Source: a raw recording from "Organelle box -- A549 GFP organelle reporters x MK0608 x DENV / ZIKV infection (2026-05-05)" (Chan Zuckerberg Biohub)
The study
Live human A549 lung adenocarcinoma cells, each well carrying one GFP organelle marker and one mCherry virus reporter, are given MK-0608 (an inhibitor of viral genome replication) or DMSO vehicle, with or without dengue or Zika virus, and imaged in 3D every 6 h on a spinning-disk confocal.

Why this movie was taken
It is one of 16 fields of well C3, an uninfected control with 30 µM MK-0608; well C2 is the uninfected DMSO control. Fields of a well may overlap and are not independent replicates. Top left: GFP-TOMM20 (mitochondrial outer membrane), a maximum projection that may miss part of the cell depth. Top right: label-free phase, one plane. Bottom left: mCherry pAL40, a dengue infection sensor; from general knowledge, such sensors are anchored in the endoplasmic reticulum and move into the nucleus when cut by viral protease. Bottom right: merge, GFP green, mCherry magenta. Four frames at 0, 6, 12 and 18 h after the first; time since drug addition is not given. 0.353 µm per pixel. Contrast is fixed, gamma 0.7; bright parts may saturate. Bleaching, drift and focus are uncorrected. Cells can move, divide or detach between frames.

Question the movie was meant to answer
Without virus but with MK-0608, how do the mitochondrial marker, the sensor signal and the cells look over 18 h, and do they change?

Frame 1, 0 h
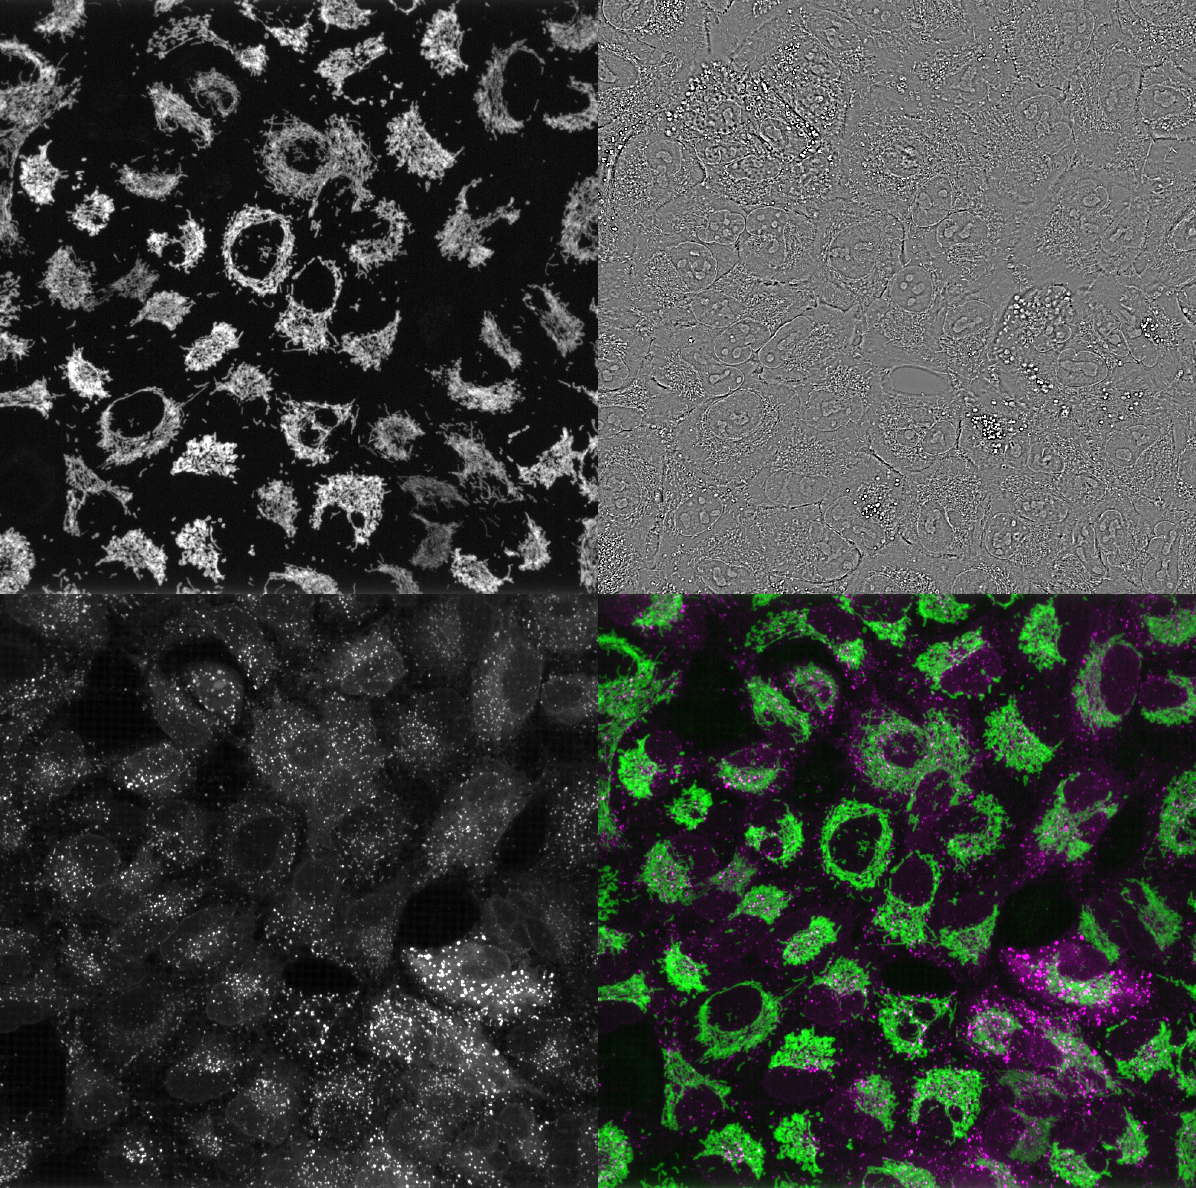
These A549 cells form a nearly confluent epithelial sheet, with large nuclei and prominent nucleoli visible in phase. GFP-TOMM20, part of the import machinery on the mitochondrial outer membrane, outlines organelles that make ATP and are continually remodelled by fusion, fission and transport along microtubules. The sensor is thought to stay tethered to the endoplasmic reticulum unless dengue protease cuts it and releases mCherry to the nucleus. MK-0608 is a nucleoside analogue aimed at viral RNA polymerase; some related analogues can also be used by mitochondrial RNA polymerase, so this virus-free well tests whether the drug itself disturbs mitochondria or cells.

At this first time point, most cells hold dense tubular networks gathered beside or around the nucleus, with short, separate mitochondria toward the periphery. There is no general fragmentation, though crowding and projection hide many connections. The sensor shows weak cytoplasmic signal plus many puncta, and most nuclei are not brighter than their surroundings, as expected without viral protease. A few neighbouring cells carry much brighter puncta, probably reflecting higher expression or mCherry accumulating in lysosomes. A few cells are packed with refractile granules or vacuoles, suggesting lipid storage or stress. With drug-exposure time unknown, this is a starting reference, not an untreated baseline.

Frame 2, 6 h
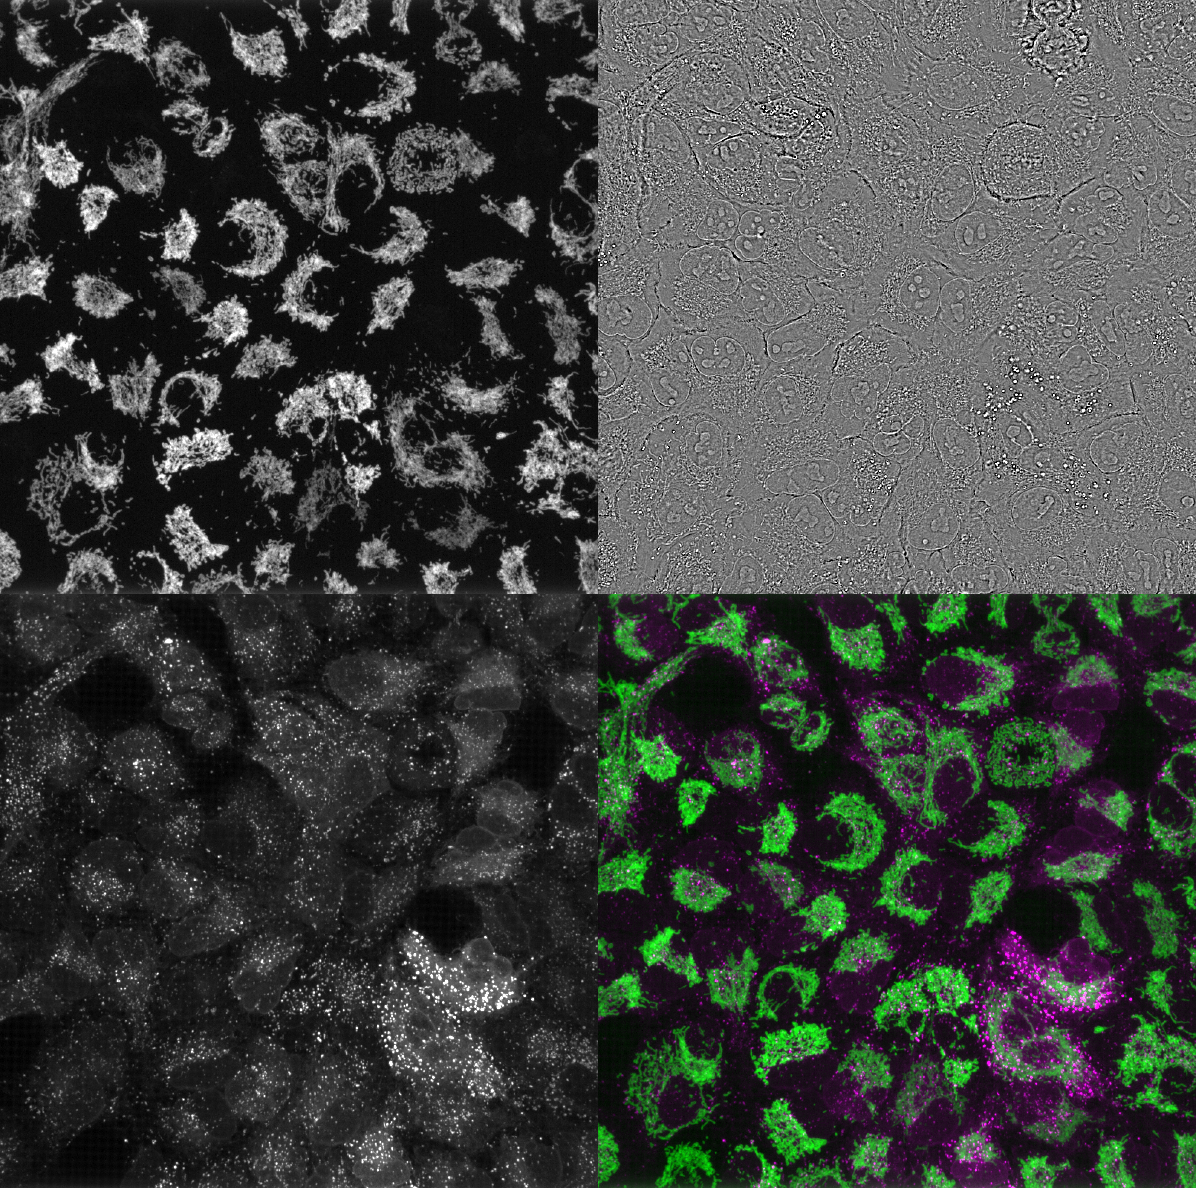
Cells in this sheet are dividing under MK-0608. At the top edge two rounded, blebbing cells are joined by a narrow waist: mitochondria run through the neck and sensor signal brightens there, as expected of daughters completing cytokinesis. A second cell, below them, has rounded and lost its nucleoli. Coarse material lines up across its middle in phase, and both mitochondria and sensor are excluded from that zone, so it is probably in metaphase with its chromosomes on a plate. Its mitochondria are mostly short and surround the plate. In other cells, CDK1 activates the fission protein DRP1 at this stage so that mitochondria can be shared between daughters [PMC10378656].

The sheet is also motile. Cells have closed a small cell-free gap, roughly 20 by 10 µm, that was open at 0 h, and one at the upper left stretches an arm in which mitochondria lie in parallel, probably along microtubules. Most interphase cells keep dense tubular networks beside the nucleus, with no general fragmentation or loss of TOMM20.

The sensor remains punctate and cytoplasmic, with no general move into nuclei. In the upper bright cell the nucleus carries about half the diffuse signal of its cytoplasm, as at 0 h. The bright cells keep their puncta, and refractile granules remain nearby but no longer coincide clearly with them.

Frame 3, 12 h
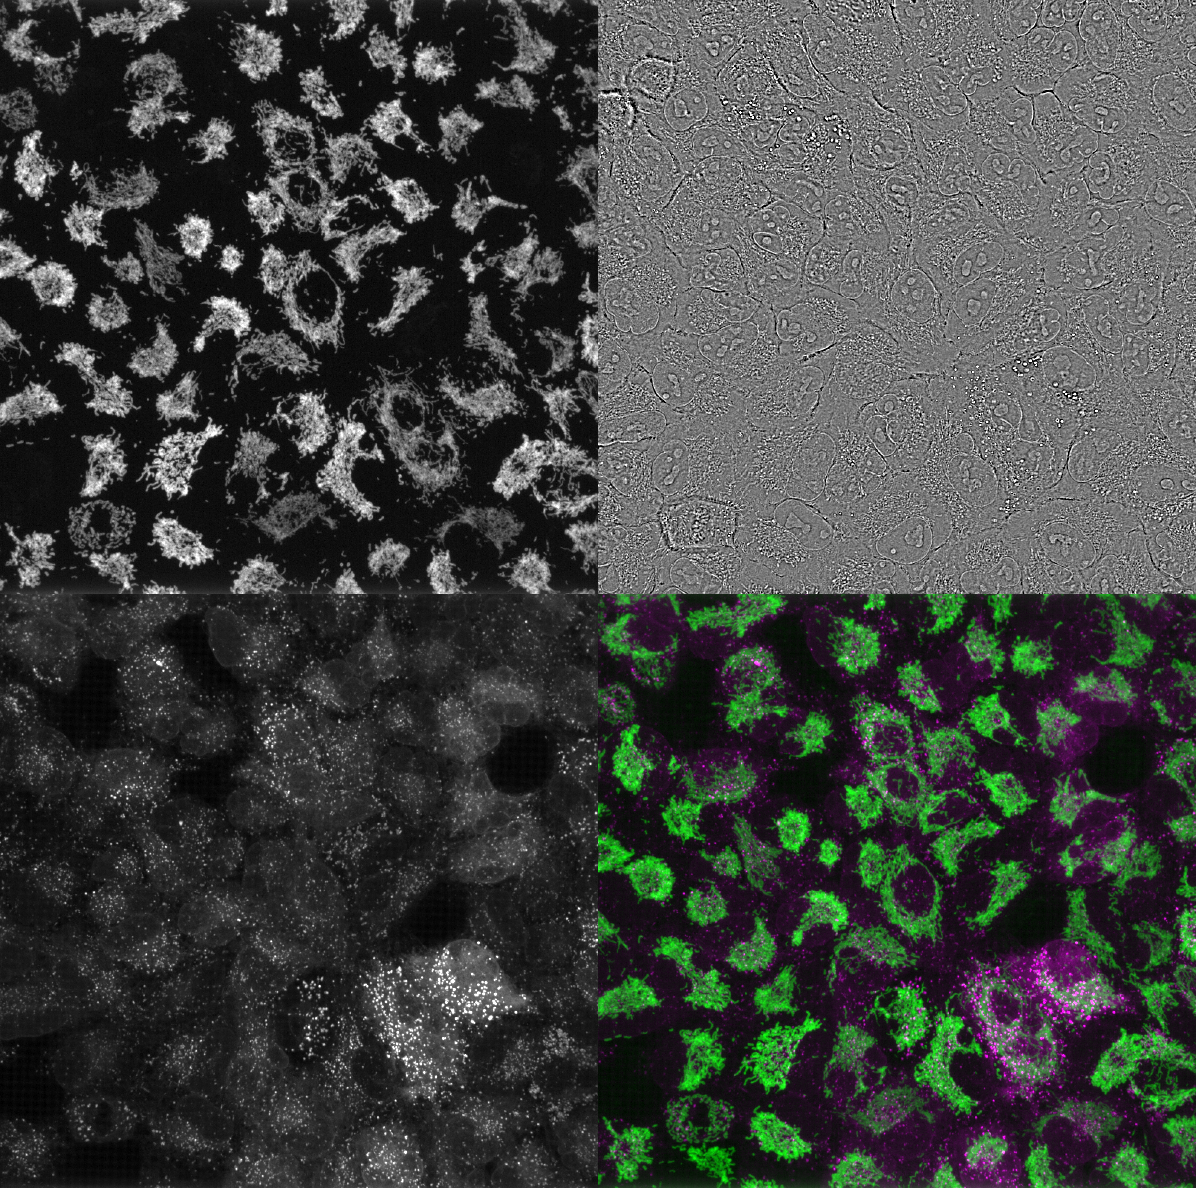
Cells keep entering and leaving mitosis under MK-0608. The metaphase-like cell of 6 h is gone, and flatter cells with compact, tubular networks fill its site; two small adjoining nuclei with nucleoli there could be its daughters. The pair that was joined at the top edge has also been replaced by flat cells with clear nuclei. At the lower left another cell has rounded where a large cell with long tubules lay before. Its mitochondria are mostly short and ring a cleared centre that also excludes the sensor, and coarse material lines up there in phase, as expected of a chromosome plate. This supports regulated mitotic fission over drug damage.

At the upper-left edge, where the long arm lay, two rounded cells now sit side by side with dim, compact mitochondria and no clear nucleoli. They may be newly divided daughters, possibly of the cell that had stretched the arm, but the 6 h gap hides the link. Elsewhere most cells keep dense TOMM20-marked networks of similar brightness.

The sensor stays mainly punctate and cytoplasmic. In the upper bright cell the diffuse signal over the nucleus now equals that of the cytoplasm, up from about half at 6 h. Puncta overlie the nucleus too, so cytoplasm above or below it is a likely cause. Refractile granules around the bright cells have thinned while mCherry puncta persist, so those granules are unlikely to be the main mCherry store, though phase samples only one plane.

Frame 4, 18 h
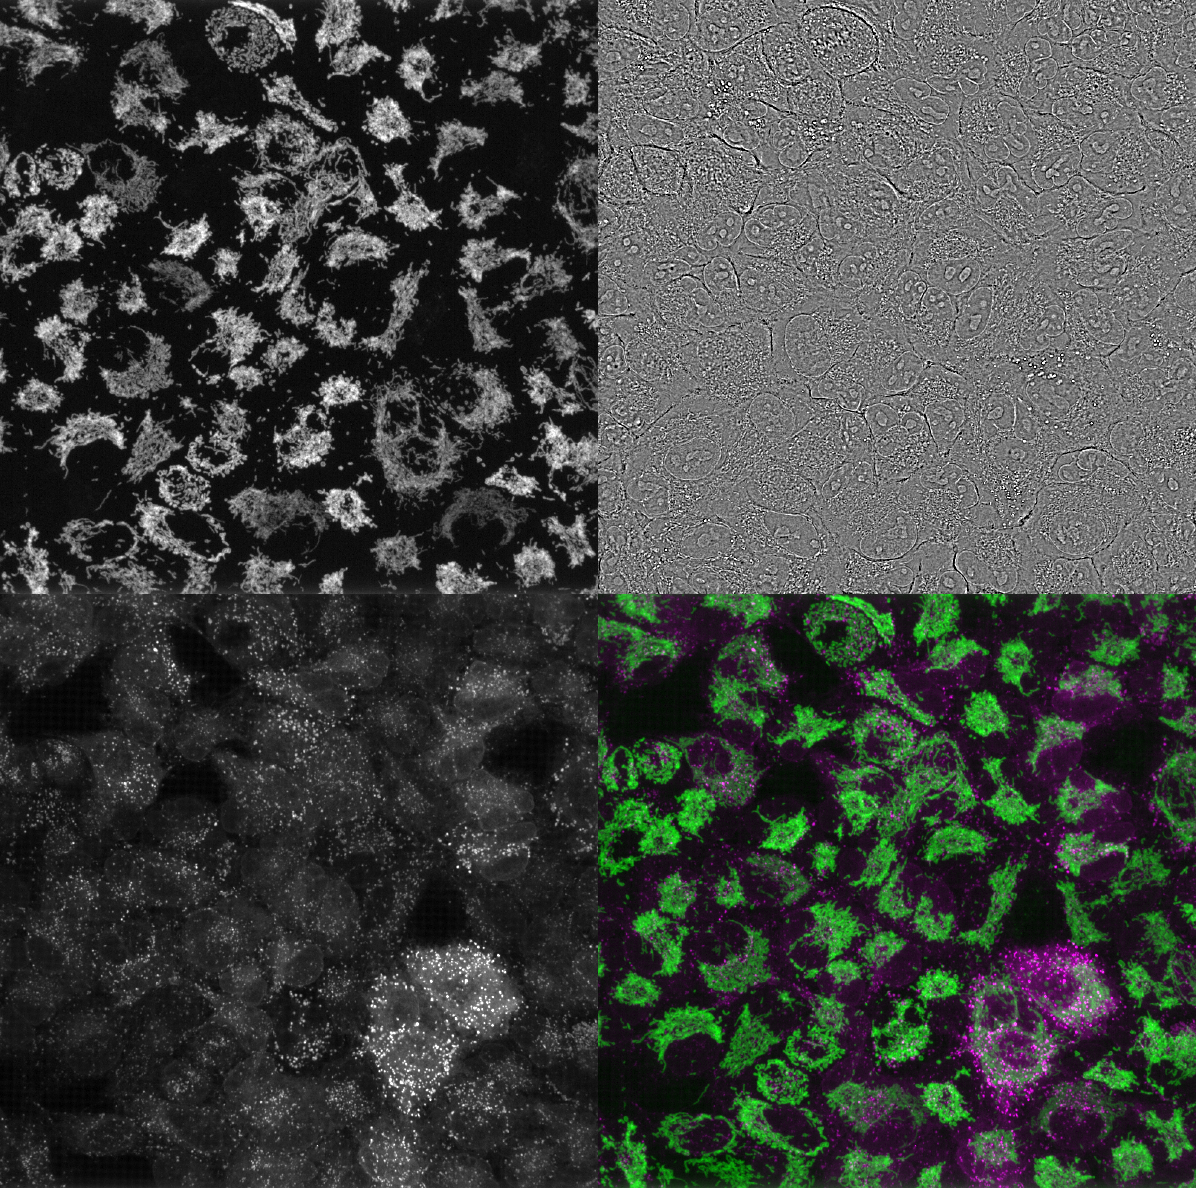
The sheet keeps dividing under MK-0608. Near the top edge a large cell has newly rounded and lost its nucleoli. Its mitochondria, mostly short, fill the cytoplasm but leave an off-centre zone clear; the sensor is excluded from the same zone and coarse material lies there in phase, as expected of mitotic chromosomes. The lower-left cell that was round at 12 h is gone, and flatter cells there carry tubular mitochondria looped around their nuclei, probably including daughters rebuilding a network. At the left edge, two small, sharply bordered neighbours with compact mitochondria and a sensor-bright spot between them occupy the place of one network at 12 h, and are probably a freshly divided pair. The rounded pair above them at 12 h is no longer round.

Elsewhere TOMM20 still marks dense tubular networks of similar brightness. The sensor stays mostly punctate and the bright cells persist. The upper bright cell's nucleus is again darker than its cytoplasm, at about half its diffuse signal, so the fill seen at 12 h did not last, which argues against release of mCherry into the nucleus. A few refractile granules remain at that cell's edge without clearly matching its puncta.

Over 18 h this field shows no obvious progressive mitochondrial damage or general sensor activation. TOMM20 shape does not report respiration, so a subtle drug effect on mitochondrial gene expression could go unseen.

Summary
These A549 cells form a living, motile and dividing sheet. TOMM20 marks mitochondria that fusion, fission and microtubule transport keep reshaping, while the sensor should stay on the endoplasmic reticulum unless viral protease cuts it. At 0 h most cells hold dense tubular networks near the nucleus, and the sensor is weak and punctate in the cytoplasm. By 6 h cells have closed a small gap, two rounded cells at the top edge are joined by a narrow waist, as in cytokinesis, and another cell is rounded with its mitochondria around a probable chromosome plate. A lower-left cell looks mitotic at 12 h and one near the top edge at 18 h. Compact pairs at the left side at 12 and 18 h are probably new daughters. After each rounding, flatter cells with tubular networks occupy the site, which fits temporary, regulated fission followed by network rebuilding. By 18 h more and smaller TOMM20 networks crowd the field. A few neighbours keep bright sensor puncta throughout, whereas large clusters of refractile granules become less conspicuous.

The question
The movie answers this well for gross changes. All four frames show tubular TOMM20 networks without obvious progressive fragmentation; the clearest changes are in mitotic or newly divided cells (6, 12 and 18 h). TOMM20 brightness within mitochondria falls by about 12% over 18 h, but three DMSO fields lose 9-12%, so bleaching or growth can explain it. Sensor puncta outside the bright cells dim by about 30% while diffuse signal rises by about a quarter; puncta also fade, by about a third, in DMSO. There is no general nuclear entry: one bright nucleus matched its cytoplasm at 12 h but was darker again at 18 h. Mitotic cells with the same cleared chromosome zone, and a pair joined at a waist, also occur in DMSO, so MK-0608 has not stopped division. Few fields, unknown drug-exposure time and no reliable measure of network length leave subtle effects open, and TOMM20 does not report respiration. The related 2'-C-methyladenosine triphosphate blocks mitochondrial RNA polymerase in vitro [PMC3499576], an effect this marker could miss.

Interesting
Some living cells are nearly dark for both reporters. One beside the bright cells, packed with granules at 0 h, stays at 18 h with a nucleus and nucleoli and far fewer granules. It has probably silenced or lost the reporters; death is unlikely. Confidence is moderate to high. A whole-cell dye and reporter DNA test would check it.

The bright cells' puncta persist for 18 h. mCherry keeps its fluorescence in lysosomes in other cells [PMC3931630], so these may be lysosomal stores in high expressers, but aggregates are possible. At 0 h granules inside these cells tend to sit on puncta, but not later or in other cells, so at most some granules are stores. Confidence is low to moderate. LysoTracker or LAMP1, with an endoplasmic reticulum marker, would distinguish them.

The lower bright network surrounds two cleared areas from 6 h on, and phase shows at least two nuclei there. Two separate networks lay there at 0 h, so these may be two closely apposed or fused cells rather than one binucleate cell. A DMSO field also holds a multinucleate cell, so the drug need not be the cause. Confidence is low. A membrane stain and 10 min imaging would show which occurs.

